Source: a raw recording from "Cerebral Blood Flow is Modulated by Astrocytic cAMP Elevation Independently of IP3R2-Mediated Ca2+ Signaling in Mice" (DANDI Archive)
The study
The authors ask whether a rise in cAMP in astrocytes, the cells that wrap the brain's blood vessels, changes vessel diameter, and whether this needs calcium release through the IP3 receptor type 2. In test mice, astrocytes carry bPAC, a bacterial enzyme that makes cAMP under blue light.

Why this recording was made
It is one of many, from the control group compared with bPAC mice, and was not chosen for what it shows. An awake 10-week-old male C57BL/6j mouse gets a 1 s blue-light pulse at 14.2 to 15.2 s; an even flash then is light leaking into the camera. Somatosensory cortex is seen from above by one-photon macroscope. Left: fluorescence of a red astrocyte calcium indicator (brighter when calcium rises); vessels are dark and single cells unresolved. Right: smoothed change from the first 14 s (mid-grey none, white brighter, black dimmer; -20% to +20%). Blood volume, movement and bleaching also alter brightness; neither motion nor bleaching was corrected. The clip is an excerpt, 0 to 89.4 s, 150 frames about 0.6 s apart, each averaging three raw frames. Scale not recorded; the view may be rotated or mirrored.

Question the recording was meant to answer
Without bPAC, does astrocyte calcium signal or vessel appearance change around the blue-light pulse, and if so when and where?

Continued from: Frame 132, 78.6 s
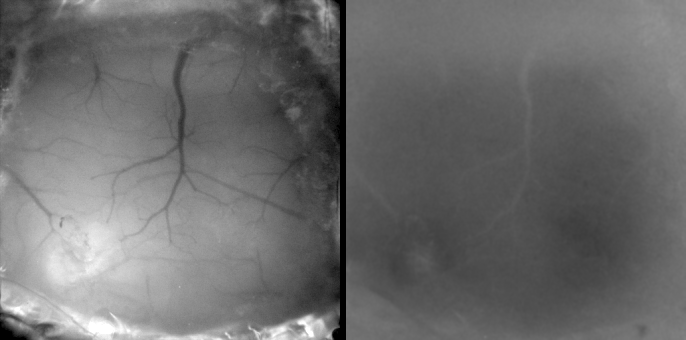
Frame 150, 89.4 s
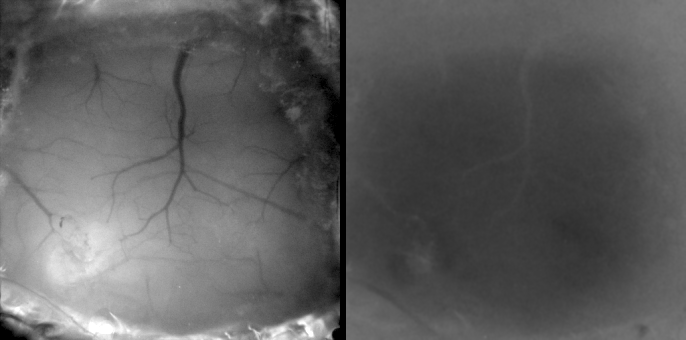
Astrocytes across the cortex complete a fifth shared calcium transient, then return to their low state. Their pooled signal climbs to about average by 79.8 to 80.4 s in the territory beside the trunk, while tissue across the trunk and around the bright patch stays lower. It drops about 9% by 82.2 s in that territory and reaches roughly 12 to 14% below average by 85.8 s, lowest where the rise led. Pumps probably clear calcium, but so fast a fall suggests that added blood absorption or movement contributes.

At 80.4 s the trunk and its own side branch are still pale. The paler arching vessel and its continuation darken barely, if at all, and after the outlines vanish by 82.2 s the trunk shows at most a trace of darkening. The artery-then-vein filling is therefore weak or missing in this smaller event, as in the third. From 83.4 s the trunk and branches grow pale again, most at 87.6 to 88.8 s, as tissue recovers 3 to 4% and then eases; the clip ends before showing whether another transient follows.

Without bPAC, these irregular events begin before the blue light and show no clear link to it; no sustained width change is visible. Arousal with noradrenaline remains a guess.

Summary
Astrocytes sit between neurons and blood vessels. In other work, noradrenaline raises their calcium through Gq receptors and IP3 receptor type 2, and deleting that receptor strongly reduces the rise at locomotion onset (PMC12293227). Here the pooled astrocyte signal rose across the cortex before any blue light, jumping at 6.6 s and peaking about 20% over average at 8.4 to 9.0 s, a rise of about 27% from its low point. It was low again by 13.8 s. Further shared rises began near 23 s (about 25%), 39 s (8%), 57 s (12%) and 78 s (13%), with smaller lifts near 53, 67 and 87 s. Pumps probably cleared the calcium between them, though the fast falls suggest that blood absorption or movement helped. The floor sank by 3 to 4% after the first event and only 1 to 2% more later, so bleaching is not the whole cause.

The dark trunk, probably a vein, paled as each rise began, and filled clearly after the first two. A paler crossing vessel, probably an artery, darkened 2 to 3 s before the trunk in those two, and weakly in the fourth. Arousal is a plausible common drive, but it was not measured.

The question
The movie answers partly. Astrocyte calcium and vessel contrast do change without bPAC, but with no clear link to the pulse. A full transient precedes it. The flash at 14.4 and 15.0 s is light leak and hides any response during the pulse. At 15.6 to 16.8 s tissue is about as dim as at 13.8 s, and it stays quiet until 22 s. The trunk is about 5% lower in contrast at 15.6 to 16.2 s and recovers by about 17 s; the probable artery does not darken, so this is not the dilation strong blue light can cause in naive mice (PMC5290324). Startle, movement or recovery from the earlier event could explain it. The event from 23 s is about the same size as the one before light, so spontaneous activity is likelier than a delayed light effect.

Other recordings agree. The same mouse awake again had shared rises near 9, 34, 63 and 75 s; under anaesthesia, with a shorter pulse, it showed none, only a slow 4% fall. A bPAC mouse was still more than 20% above average at 15.6 s, after the pulse. A second control mouse did rise just after its pulse, so single control trials can mislead. No width change is measurable here, but small ones could be missed.

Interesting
First, tissue on the bright-patch side of the trunk rises most and usually falls lowest (7.2, 12.0, 25.2, 30.0 s). Its lead in time is only about 0.2 s in the first two events and absent later, less than one frame, so size is the firmer difference. Astrocytes there may receive denser noradrenergic input; local blood volume could also shape this. Imaging a noradrenaline sensor with haemoglobin correction would test it.

Second, the trunk's early paling is similar in every event (contrast down to about 11%), while the later filling grows with event size (14.0 and 13.6% after the two largest, 12.6 to 12.9% after the rest). In other mice, large draining veins lose haemoglobin at the start of locomotion, regardless of bout size, before arteries and veins of the cortex fill in proportion to it (PMC11931294). The same may be happening here. Confidence is moderate for the pattern, because the paler vessel moves the opposite way, and low for the cause; labelled plasma, identified vessels and a movement record would test it.

Third, the bright patch's core shows the smallest percentage rise (20% against 27% in the first event). Its whited-out look is display clipping, not camera saturation, and in absolute brightness it rises about as much as tissue across the trunk. Extra steady fluorescence, rather than injured or unresponsive astrocytes, may be enough to explain it; two-photon imaging and GFAP staining would distinguish these.

